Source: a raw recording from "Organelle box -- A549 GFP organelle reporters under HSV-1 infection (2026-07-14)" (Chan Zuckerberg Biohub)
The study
Live A549 human lung adenocarcinoma cells, each well carrying one GFP-tagged organelle marker, are left uninfected or infected with mCherry-tagged herpes simplex virus 1 (HSV-1) at MOI 3 and imaged on a spinning-disk confocal every 3 h.

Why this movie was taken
It is one uninfected control field (well A5) of 18 for this marker, beside 32 infected fields; nobody chose it for what it shows. Top left: GFP-tagged PNPLA2, a marker for lipid droplets. Top right: label-free phase reconstructed from brightfield, one plane. Bottom left: the virus's mCherry channel, one plane; no virus was added here. Bottom right: Hoechst (DNA), one plane. There are 7 frames, at 0, 3, 6, 9, 12, 15 and 18 h after virus was added to the infected wells; 0.351 µm per pixel. GFP is a maximum projection that may not span the cells' whole depth. Fluorescence is shown with gamma 0.7 and fixed contrast, and the brightest parts can saturate. Bleaching, drift and focus are uncorrected. Cells can move, divide or detach unseen between frames, and fields of one well may overlap.

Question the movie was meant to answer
Without virus, what do the PNPLA2 signal, the cells and their nuclei look like over 18 h, as a baseline for the infected wells?

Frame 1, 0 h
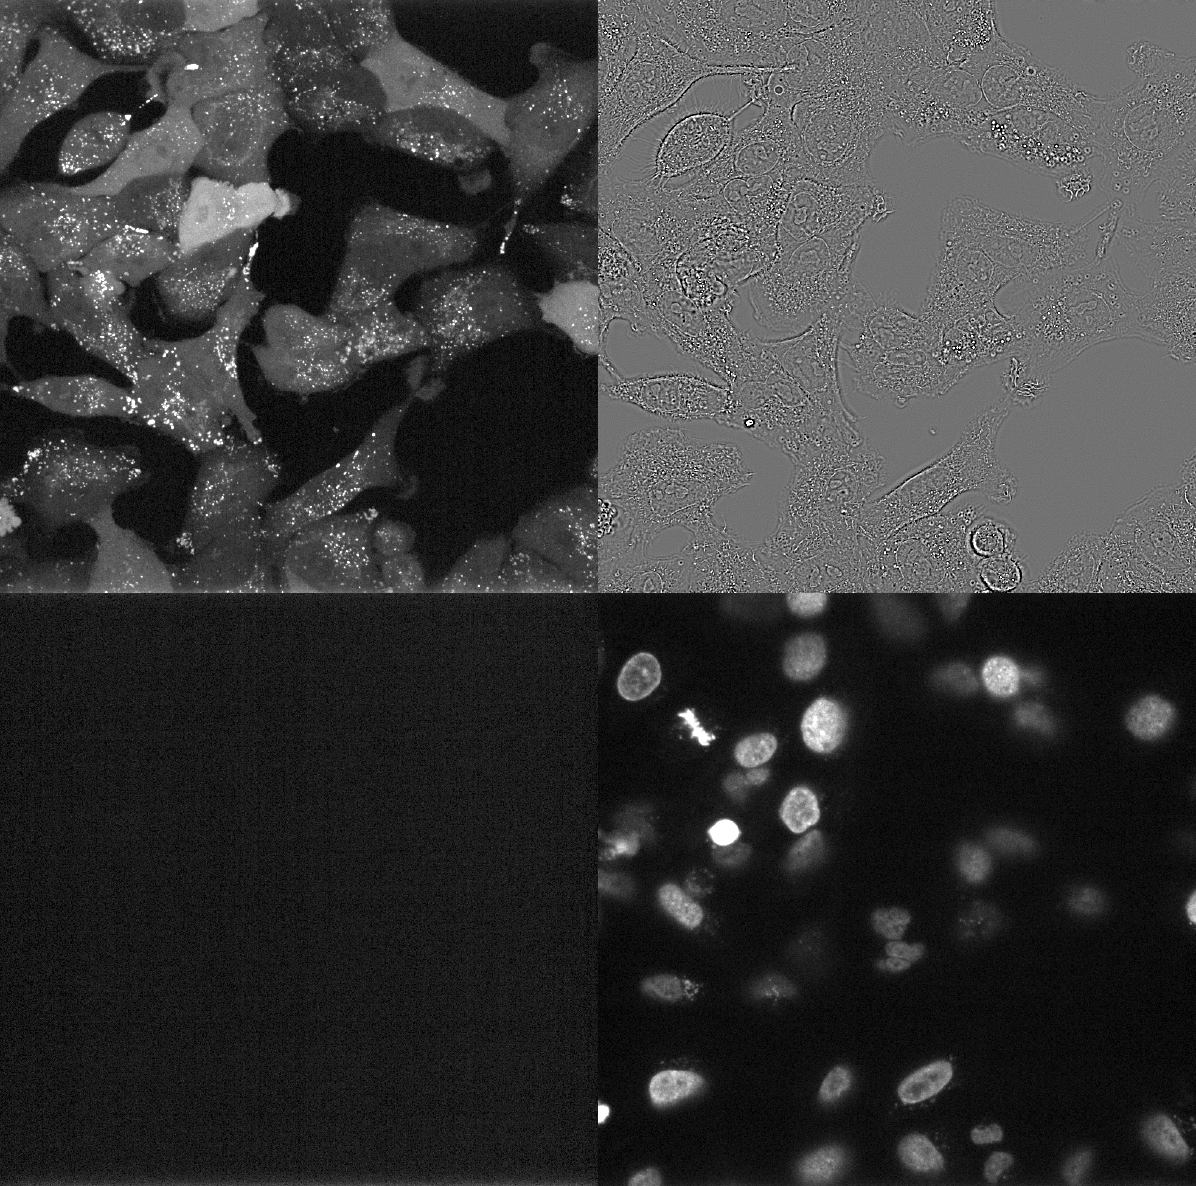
These A549 cells are lung adenocarcinoma epithelium growing as a patchy monolayer, and they store neutral fat in lipid droplets. PNPLA2 (ATGL) is known to start triglyceride breakdown at the droplet surface, releasing fatty acids for membranes, signalling or mitochondrial oxidation. Tagged PNPLA2 therefore reports where the lipase sits, not how much fat is present or how fast it is broken down. The infected wells test whether HSV-1 alters this system; this well shows what growth, division and time in culture do alone.

At the start, PNPLA2 divides between bright puncta, probably droplet-associated, and a diffuse cytoplasmic pool. Expression and puncta number vary widely between neighbours: one very bright cell is almost uniformly diffuse, perhaps because lipase exceeds the available droplet surface. Some cells hold clusters of refractile granules in phase that could be droplets or other vesicles.

The population is cycling: a spindle-shaped cell carries condensed chromosomes in a metaphase-like plate while keeping its PNPLA2 puncta, and two small rounded cells with paired small nuclei are probably recent daughters. One compact, intensely Hoechst-bright nucleus may be dying or mitotic. Most nuclei are smooth interphase ovals, though a few are lobed. The mCherry channel is blank, as expected without virus.

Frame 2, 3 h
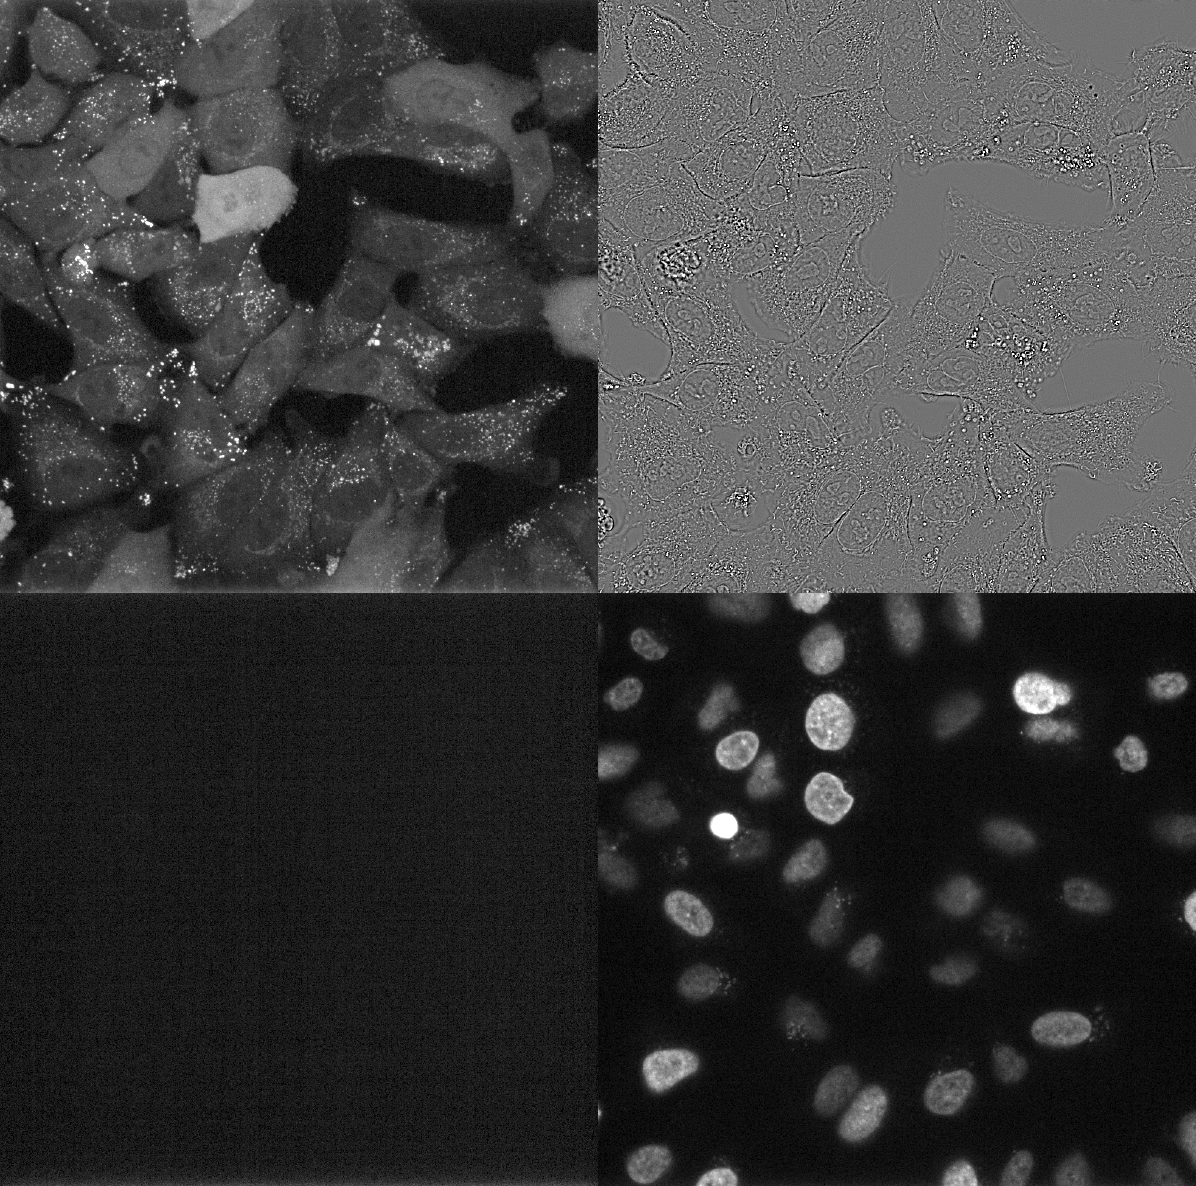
The uninfected cells keep dividing, moving and spreading, so open space roughly halves, from about 22% to 10% of the field, without virus. The metaphase plate is gone after 3 h, and smaller interphase nuclei now lie nearby. This fits completed mitosis, though the gap between frames leaves their parentage uncertain. At the right edge, a broad cell with one large round nucleus has given way to two narrower cells with small, ragged nuclei, probably a division completed within this interval. The two rounded cells have also disappeared, probably by flattening into the monolayer as daughters do after division.

The compact Hoechst-bright nucleus remains round and dense in nearly the same place, so the earlier "dying or mitotic" reading now favours a pyknotic, dead cell.

PNPLA2 stays split between puncta and a diffuse pool, but the brightest puncta fall by about 44% in number while the diffuse pool dims by only about 16%. Uniform bleaching or dimming of that size would remove about a quarter of them, so it explains only part; droplet turnover, lipase redistribution or focus could supply the rest. The very bright cell remains diffuse as it moves, so its pattern is stable. Faint Hoechst specks beside several nuclei are probably dye in lysosomes. The mCherry channel remains blank.

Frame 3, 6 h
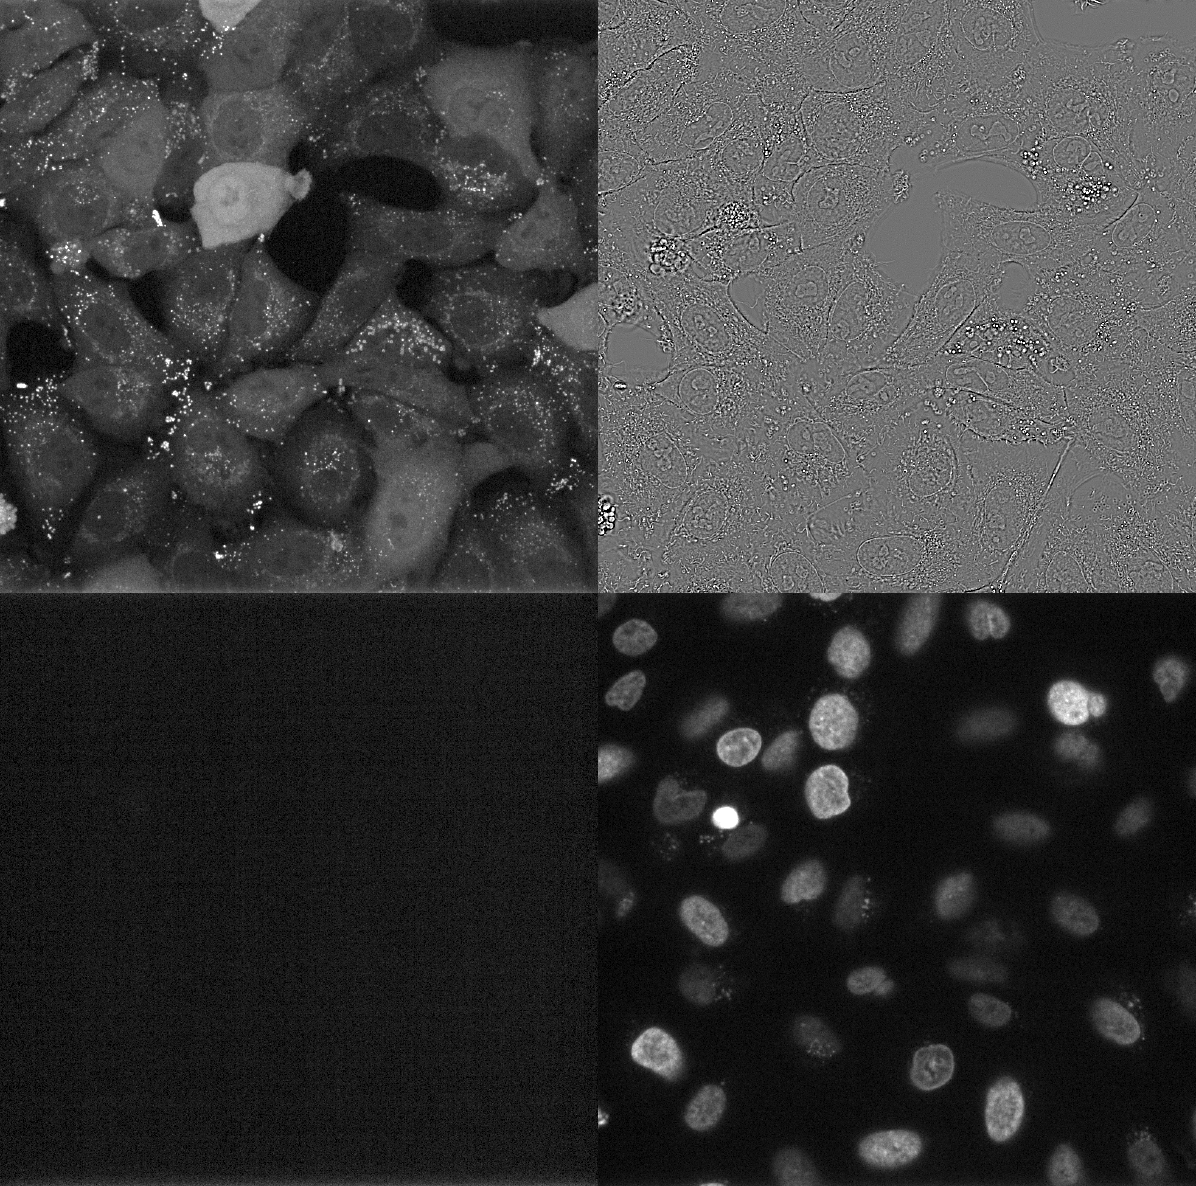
The uninfected monolayer keeps rearranging: cells flatten and crawl into open space, largely closing the gaps toward the lower right, while the central gap only narrows. No clear mitotic figure is visible, so spreading and migration probably account for most of this.

PNPLA2 remains both punctate and diffuse, but its puncta move within cells. In one central cell, a dense cluster has opened into a broader band of larger spots that roughly matches refractile granules in phase, strengthening the droplet reading there. Some cells below now show fine puncta ringing the nucleus, perhaps through microtubule transport or flattening. The very bright, diffuse cell again bears a small protrusion facing the gap, as it did at 0 h but not at 3 h. It is folded and textured in phase, so a ruffling, advancing edge is more likely than a bleb; the nucleus stays intact.

Irregular nuclei also occur without virus: one persistently budded nucleus has a more distinct side lobe, and another shows a Hoechst-bright rim with bright chromatin inside, which could be focus or early condensation. The pyknotic nucleus persists, and mCherry remains blank.

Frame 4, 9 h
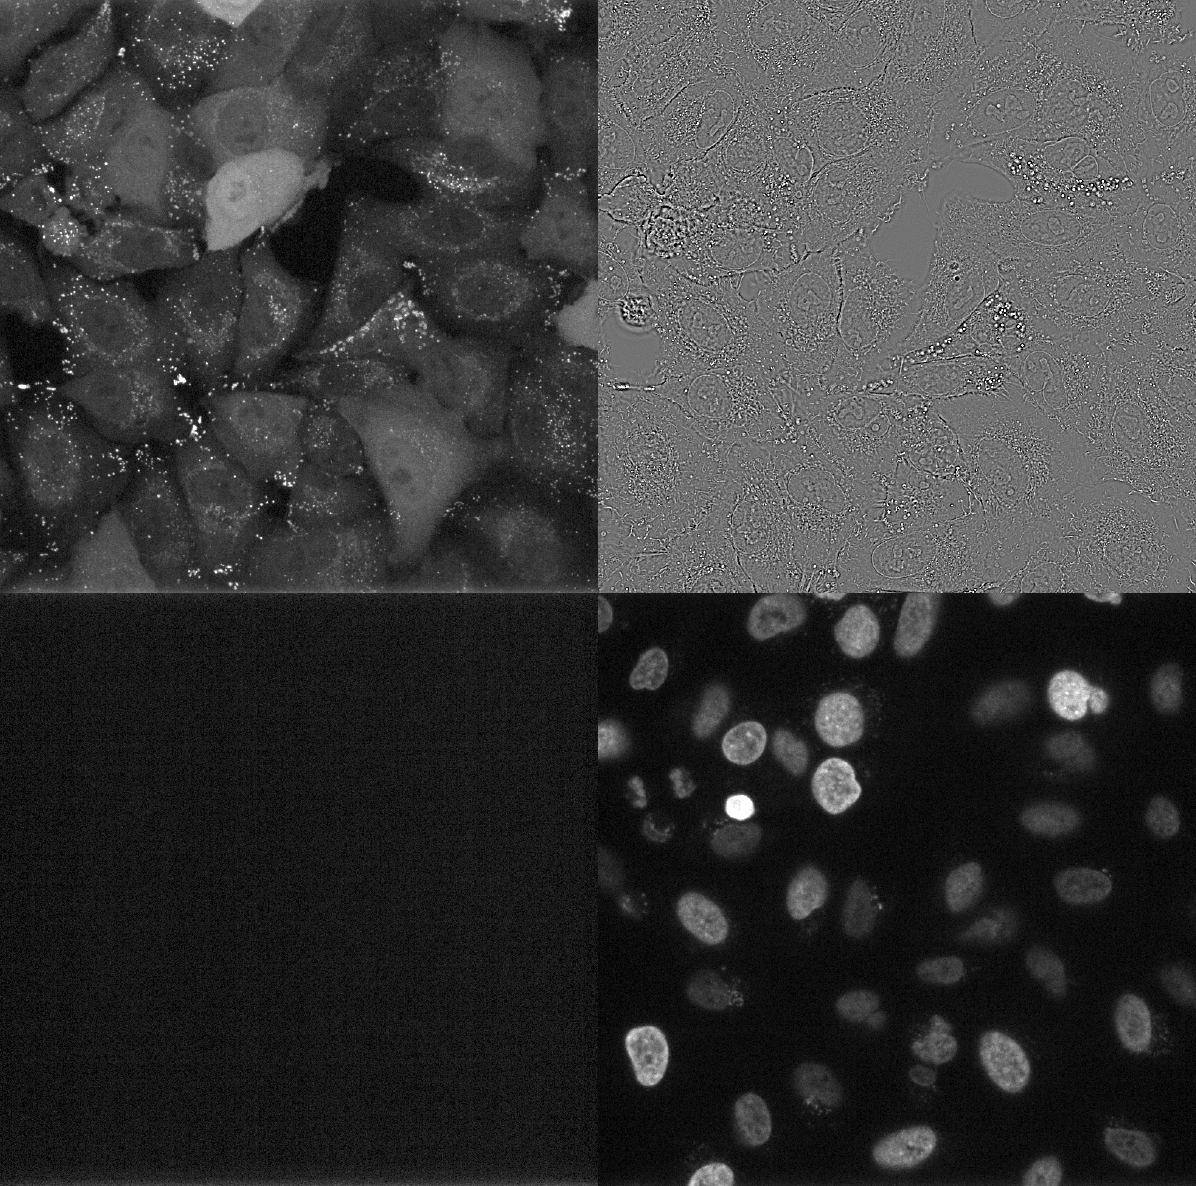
Uninfected cells are still cycling. Where a dim, notched interphase nucleus lay at 6 h beside the pyknotic one, two small, ragged, facing chromatin masses now sit about a nucleus-width apart, fitting late anaphase or telophase. The notched nucleus is the likely parent.

The nucleus with the Hoechst-bright rim at 6 h is gone. Nearby are a multi-lobed nucleus and a small separate DNA body, and the rounded cell there has given way to smaller profiles. This favours early condensation over focus, and probably a mitosis with missegregated chromosomes, though nuclear fragmentation remains possible.

PNPLA2 keeps both pools. The droplet-rich central cell has drawn into a narrower shape, with its puncta packed along its margins, and an upper cell's puncta form an elongated band. Both match refractile granules in phase, so droplets are probably carried along as cells reshape. The bright, diffuse cell's protrusion has flattened into an irregular edge, suggesting motility rather than death. mCherry stays blank.

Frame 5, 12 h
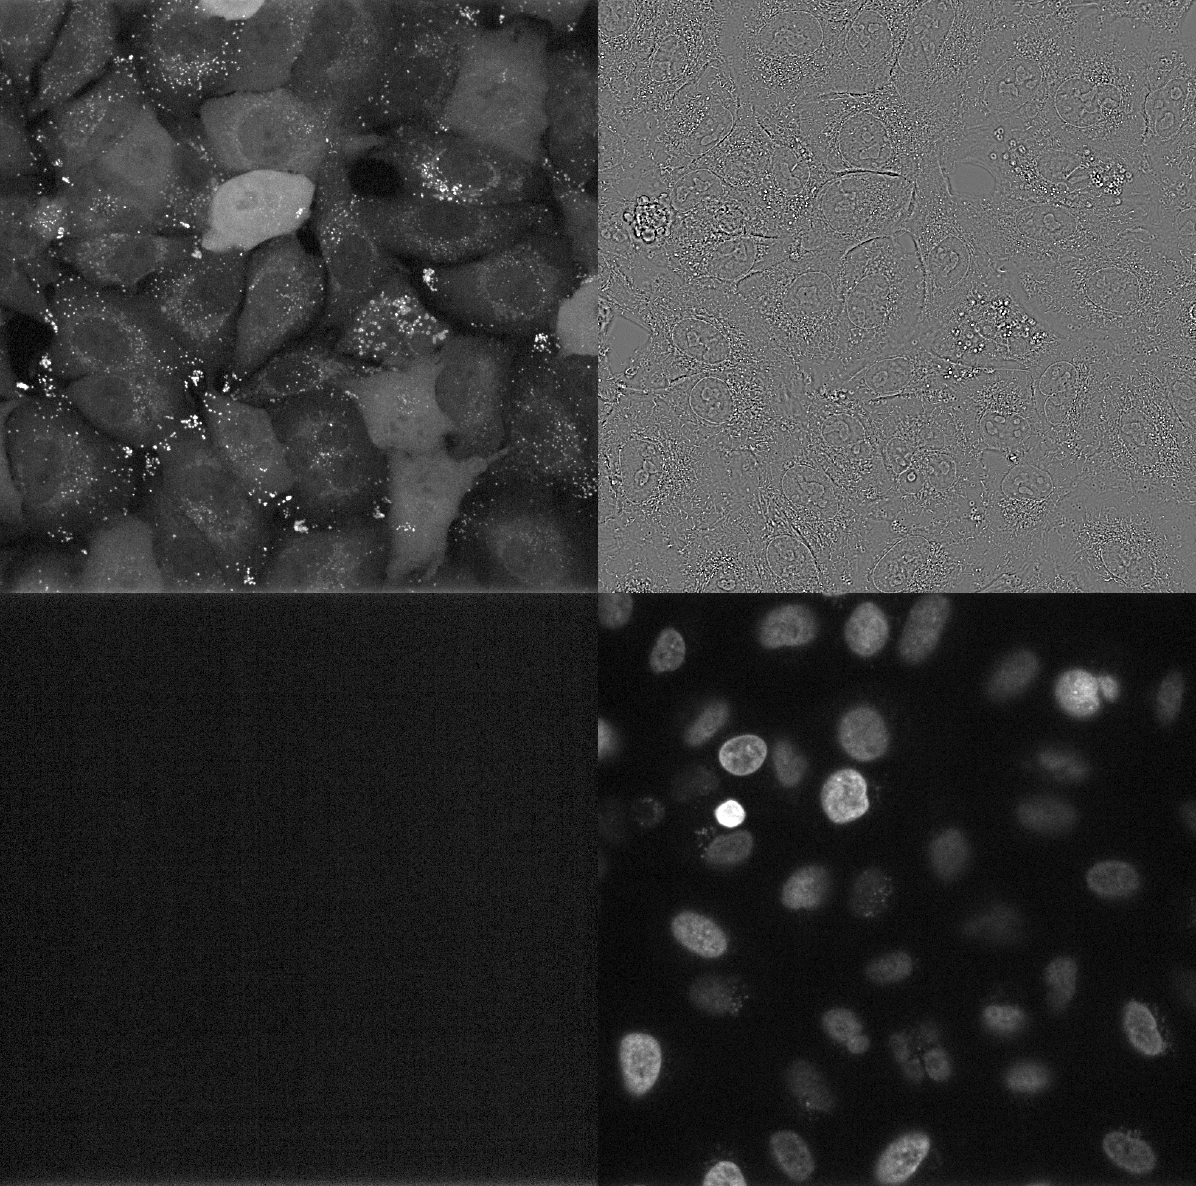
An uninfected cell has divided and passed its PNPLA2 pattern to both daughters. The large, moderately bright, diffuse cell with one big oval nucleus at 9 h is now two adjoining cells, each diffuse and similarly bright, with a smaller nucleus. A cytosolic pool would be shared this way at cytokinesis, so brightness probably reflects lineage as well as expression. The separated chromatin masses near the pyknotic nucleus are gone; dim, smooth nuclei there fit decondensation after telophase.

The multi-lobed nucleus and its small companion are now a cluster of about four rounded nuclei of unequal size inside one flat, spread cell that keeps its PNPLA2 puncta. The boundary that separated two small profiles there at 9 h is no longer visible, so this division probably missegregated its chromosomes and then failed cytokinesis, leaving a multinucleated cell. Smooth nuclei with nucleolus-like bodies in phase argue against apoptotic fragmentation.

The central gap has shrunk to a small hole as neighbours advance, and the very bright cell has withdrawn its ragged edge. The droplet-rich central cell has spread again, its puncta and refractile granules spreading with it, so its narrowing was reversible. Some nuclei look softer, possibly from focus. mCherry stays blank.

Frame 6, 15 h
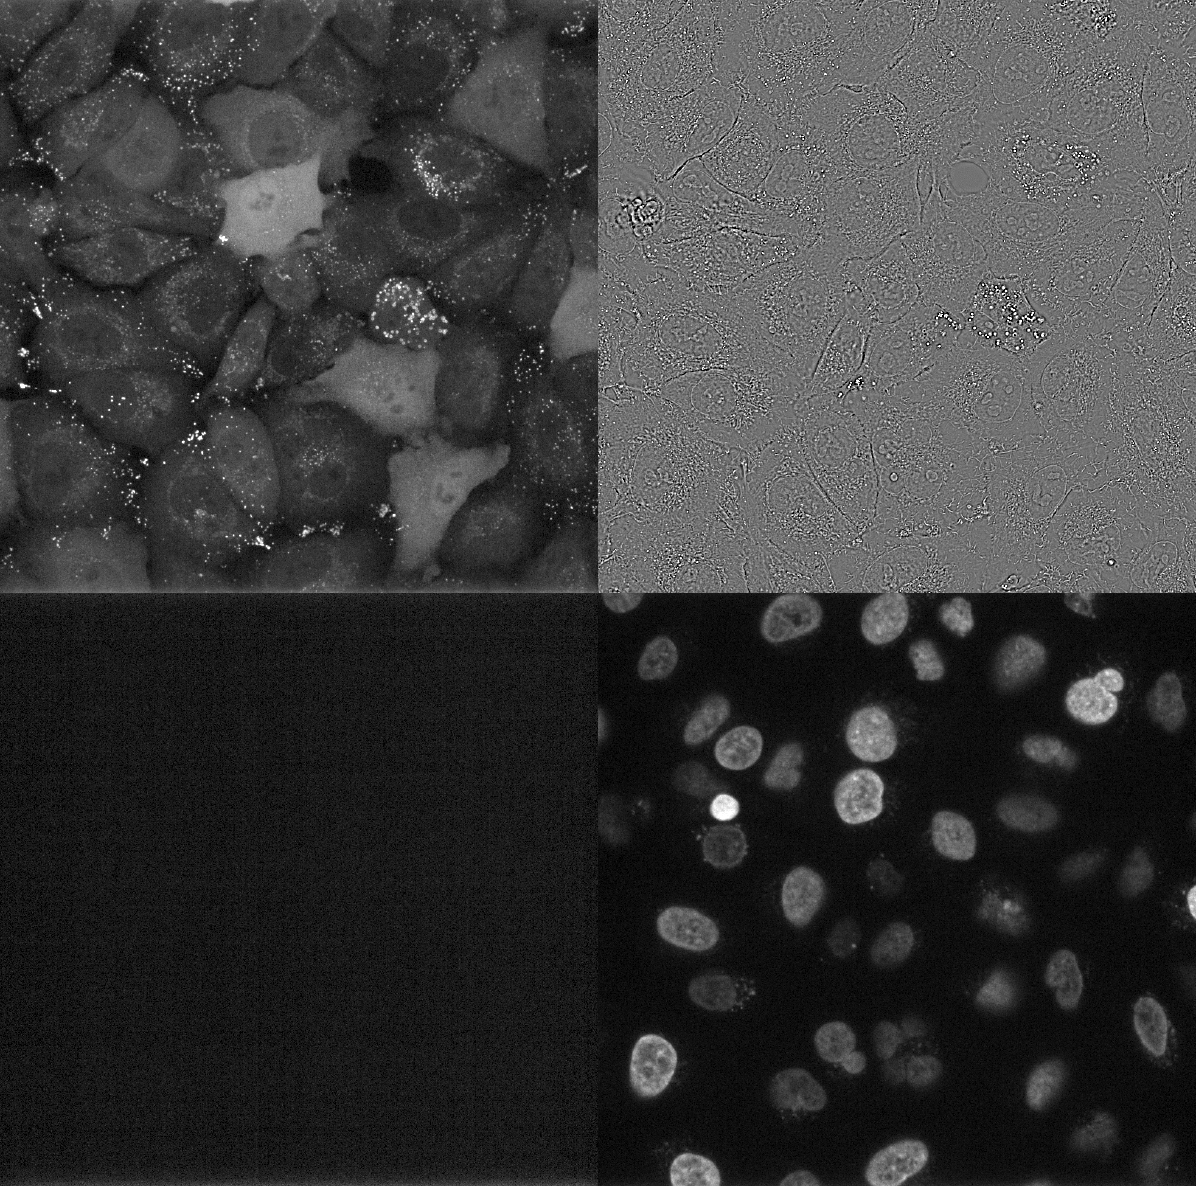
Uninfected cells are still dividing in the crowded monolayer, with three probable divisions in this interval. A long, oval nucleus near the upper edge has given way to two small, ragged ones, fitting daughters just out of telophase. An elongated cell below the very bright one, and a broad cell further right, have each been replaced by two smaller cells with smaller nuclei. The daughters' PNPLA2 is low and finely punctate, like their parents', though lineage is inferred across the 3 h gap. A spindle-shaped cell beside the pyknotic body now has a Hoechst-bright nuclear rim, possibly early condensation.

The droplet-rich central cell has become compact, packing its bright PNPLA2 puncta and refractile granules together. Its nucleus is brighter in Hoechst and mottled, but it was already dim and mottled at 3 and 6 h. The mottling is therefore not new, and the gain in brightness could be the nucleus entering the focal plane as the cell thickens; another contraction fits better than mitotic entry or death. In the other droplet-rich cell, puncta and granules have gathered into an arc around the nucleus.

The multinucleated cell and budded nuclei persist, so these shapes last for hours without virus. Sharper chromatin elsewhere is probably focus. mCherry stays blank.

